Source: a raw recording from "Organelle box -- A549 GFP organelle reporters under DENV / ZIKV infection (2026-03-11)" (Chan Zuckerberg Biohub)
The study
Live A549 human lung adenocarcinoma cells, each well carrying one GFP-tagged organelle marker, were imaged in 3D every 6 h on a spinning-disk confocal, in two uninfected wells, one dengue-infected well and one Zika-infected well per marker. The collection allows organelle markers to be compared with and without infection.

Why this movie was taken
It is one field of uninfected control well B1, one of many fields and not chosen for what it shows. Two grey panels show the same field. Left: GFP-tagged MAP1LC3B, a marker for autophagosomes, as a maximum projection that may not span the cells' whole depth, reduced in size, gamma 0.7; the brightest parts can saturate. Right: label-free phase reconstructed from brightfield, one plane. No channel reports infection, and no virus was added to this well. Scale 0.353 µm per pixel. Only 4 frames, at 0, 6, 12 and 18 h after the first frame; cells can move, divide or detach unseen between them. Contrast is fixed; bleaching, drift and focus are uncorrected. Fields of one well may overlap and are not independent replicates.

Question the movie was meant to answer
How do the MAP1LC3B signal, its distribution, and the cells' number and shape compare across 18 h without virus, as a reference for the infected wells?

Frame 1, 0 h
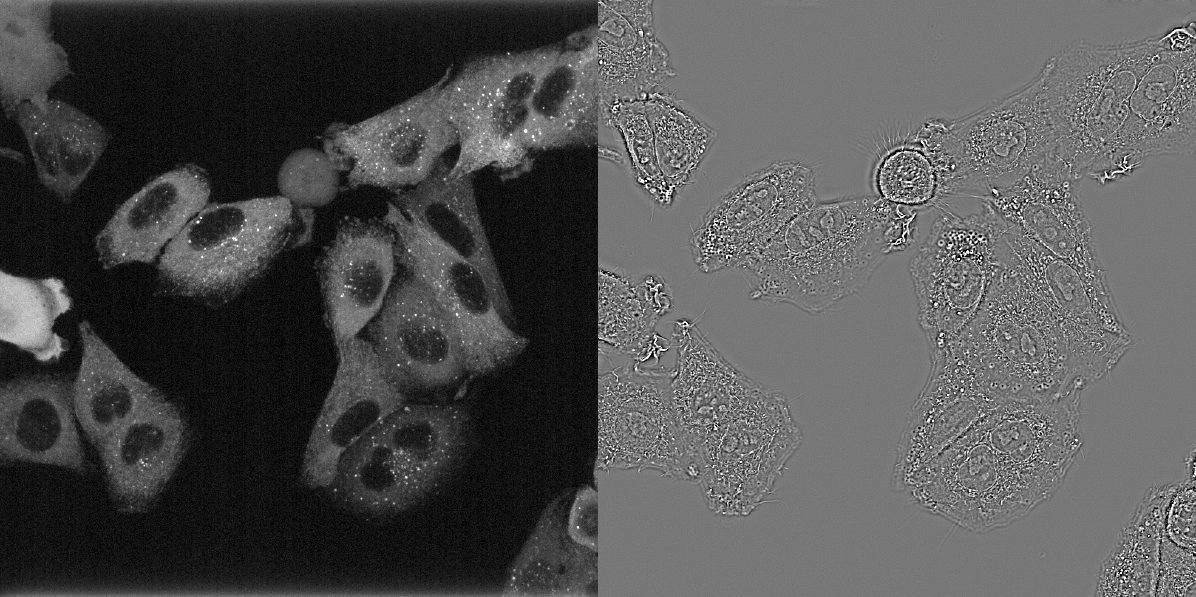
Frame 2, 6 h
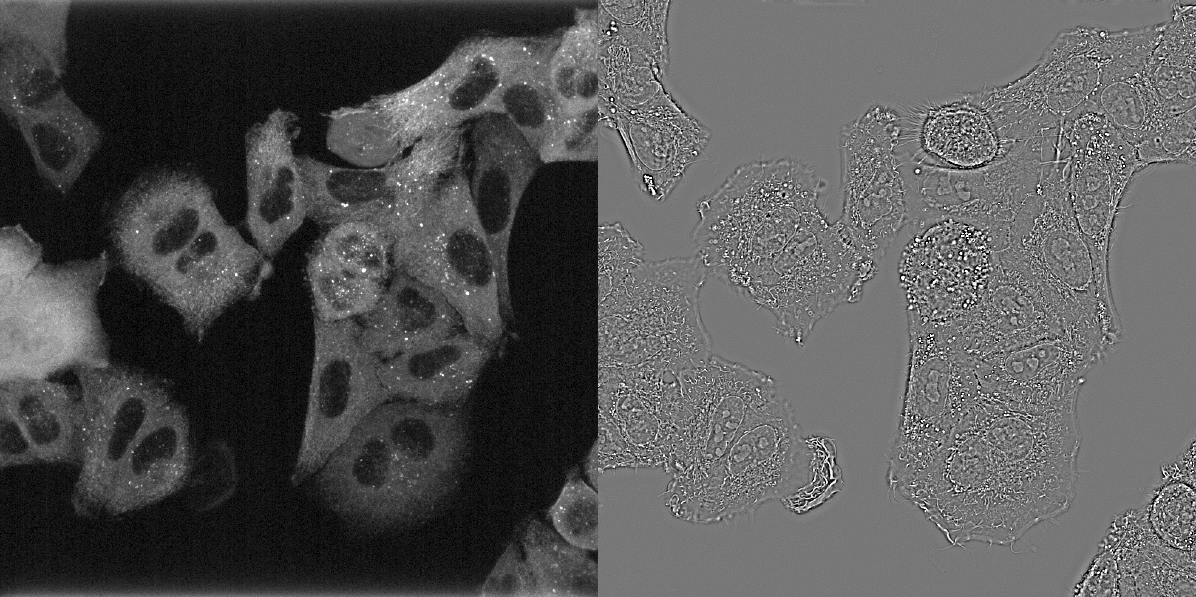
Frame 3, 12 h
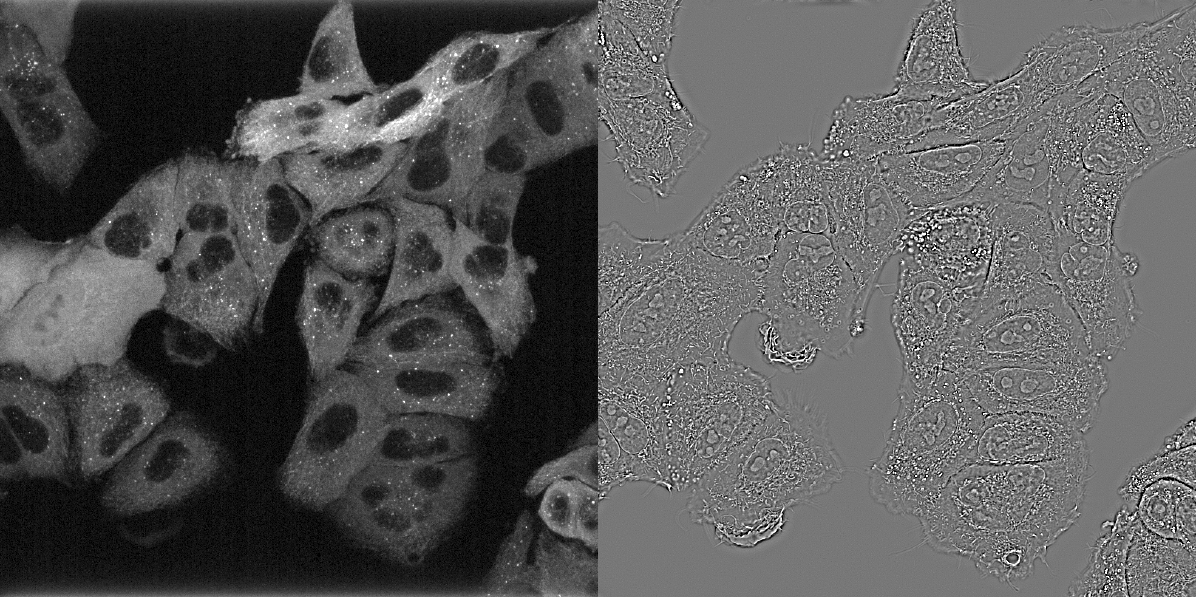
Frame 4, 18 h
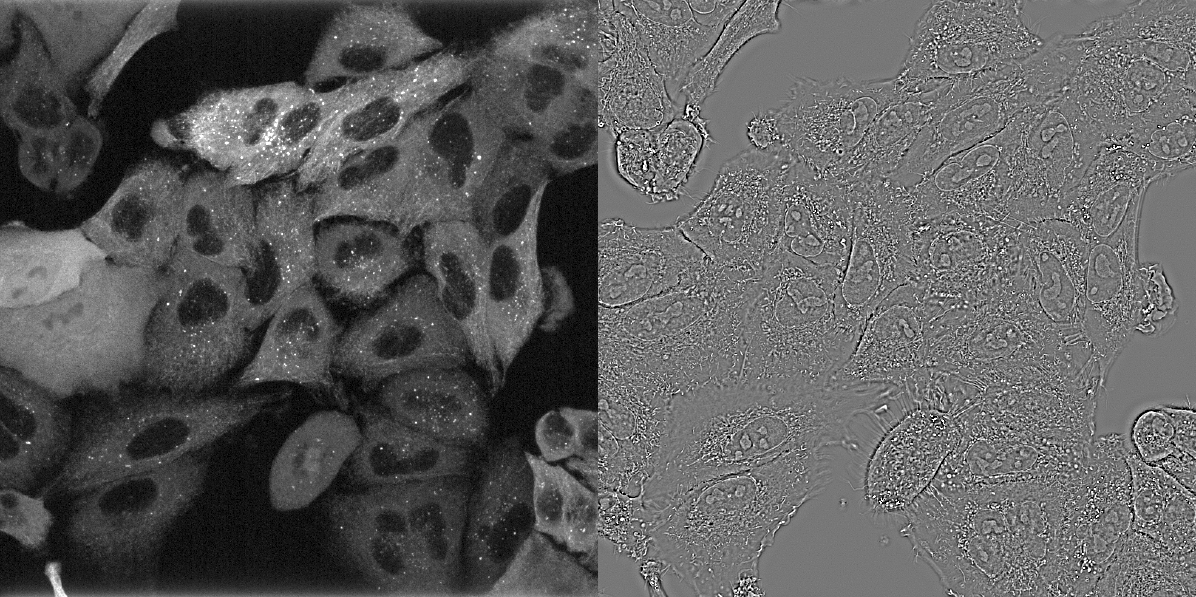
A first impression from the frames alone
A puncta-poor cell state in which LC3B fills the nucleus. A minority of cells have even LC3B through cytoplasm and nucleus, few puncta and only small nucleolus-like dark patches. The broad left-edge cell keeps this pattern as it flattens, and at 18 h it lies against a second smooth, bright cell. Equally bright upper-edge cells keep dark nuclei and many puncta, so expression level alone does not explain it. Two cells of this kind in contact raise the possibility of a heritable clone, for example one carrying cleaved GFP, a poorly lipidated reporter or blocked nuclear export or deacetylation of LC3. Such cells would dilute or bias puncta counts in the infected wells.

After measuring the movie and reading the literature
Rare cells with smooth GFP filling the nucleus
In one uninfected field, three cells glow evenly through cytoplasm and nucleus with almost no dots, unlike their neighbours, and most probably carry GFP that no longer acts as an autophagosome marker, though what the GFP is was not tested.

What cannot be tested comes first: these movies cannot say what the GFP in the smooth cells is, whether the state is inherited, or show it in single optical sections.

In the main field most cells have cytoplasmic LC3B-GFP with puncta and a dark nucleus. Two cells at the left edge and one at the upper left do not. I marked nuclei from phase: at 18 h 3 of 30, and at 12 h 1 of 29, combined a nuclear/cytoplasmic ratio of 0.83-1.06 with only 0-2.8 spots per 1000 pixels. The other 55 marks all had at least 7.4. The ratio alone is not enough: 4 of those 55 also reached 0.84-1.42, in punctate cells, and thick cells elsewhere did the same. My earlier hand-picked comparison (0.24 against 1.06) chose ordinary nuclei because they were dark, so it exaggerates the gap.

Maximum projection can fill a nucleus with overlying signal. It is unlikely here: GFP dips fall on phase nucleoli, and flat neighbours in the same projection stay dark. Brightness is not the cause, since both kinds overlap in level. Synthetic spots were mostly recovered in the left-edge cells, but only 2 of 5 at 0 h and fewer in some dim cells.

The left-edge pattern lasts through 4 of 4 frames. The second cell is already there at 6 h, not first at 18 h. They may be sisters; no division was recorded.

Of 5 other movies, 1 clearly repeats it, in the Zika well. The 3 other uninfected fields gave no clear flat case: one had a rounded, possibly mitotic candidate, one very dim cells, one none. The dengue field had none. Infection is not required, and the frequency is unknown.

The likeliest cause, about 60%, is GFP that does not behave as LC3: a truncated or mis-integrated tag, or contaminating cells. The nearest paper opened, PMC2843706, found EGFP equal between nucleus and cytoplasm and EGFP-LC3 about 1.8-fold nuclear. This fits free GFP, but some of my values reach 1.45-1.69, and unlipidated or unretained LC3 stays possible. Blocked export is weaker: it did not shift EGFP-LC3 in that study. Lysosomal release of GFP is an unlikely source (abstract only).

The record gives no construct or clonality, and no paper was found. What is left as new is only a rare smooth minority in this line. Puncta counts would do well to flag such cells; a blot or LC3 stain of sorted cells would settle the cause.

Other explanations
1. Intact GFP-LC3B poorly lipidated or not held in the cytoplasm; about 20-25%. For: G120A EGFP-LC3 cannot be lipidated and is nuclear; mutant ATG4B holds EGFP-LC3 out of the nucleus, so loss of such retention could look like this. Against: average N/C is nearer EGFP's. Images cannot separate it from free GFP.

2. Transient physiological state (acetylation, blocked export); about 10%. For: nuclear LC3 shuttling is described. Against: constant in the left-edge cells for 18 h among dark-nucleus neighbours; blocking export or mutating the NES left EGFP-LC3 distribution unchanged; leptomycin B gave nuclear puncta in another cell type.

3. Overlying cytoplasm in the maximum projection; under 5% for the flat left-edge cells. Against: nucleolar dips, and flat neighbours in the same projection reach N/C 0.10-0.3. For: it does occur elsewhere; thick punctate cells reach 0.7-1.5 and 4 of 55 other marks reach 0.84 or more. Optical sections not available.

4. Mitosis: excluded for flat cells with nuclear outlines and nucleoli; may explain rounded smooth cells (main 0 h and 18 h, uninfected1_0 18 h).

5. High expression or saturation: rejected as sole cause.

6. Infection: not required, since the main well is uninfected.

7. Autofluorescence: unlikely for the bright cells, open for the dimmest ones in uninfected2_6 and ZIKV_4.

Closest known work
PMC2843706 (opened) is nearest: N/C of EGFP-LC3 (about 1.8), G120A and EGFP (equal) in COS-7 and HeLa. Same: even fill is its EGFP pattern, and nuclear soluble LC3 is described. Differs: other cells, transfected reporter; the passages I read do not describe a rare persistent smooth minority among dark-nucleus cells. What is left as new is only that minority in this A549 line.

PMC13622259 (opened): nuclear LC3 trafficking in trabecular meshwork cells. Differs: drug or stretch induced, nuclear puncta.

PMC11037917 (opened): random integration of the large split-mNeonGreen fragment gives heterogeneous expression. Differs: level, not localization; whether this dataset used such a tag is unknown.

PMC9385206 (abstract only): GFP is efficiently degraded in mammalian lysosomes.

PMC7262597, PMC9738635 (abstracts only): acetylated Atg8a, deacetylated nuclear LC3; not this cell class.

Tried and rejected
- N/C alone as classifier: failed; spot density and smoothness are needed too.
- Expression level: no dependence within groups.
- Missed puncta because of brightness: mostly rejected for left-edge cells, weaker at 0 h and in dim smooth cells. In ordinary patches the added-spot count was -3 to +5, because peaks are already crowded, so that control is uninformative there.
- Automatic smooth-window map, 24 frames, thresholds set after seeing the cells: flagged the left-edge and upper-left cells (main 1.6-6.3% of cell windows) and ZIKV_4 (3.2-4.6%). uninfected2_6 gave 0.7-2.8%, from very dim or mitotic cells. uninfected1_0, uninfected1_7 and DENV_6 gave at most 0.3%. It also flagged small patches of ordinary cells and missed the narrow ZIKV cell at 0 h, so these are not cell frequencies.
- Clonal clustering: not testable; two or three such cells per field, fields may overlap.

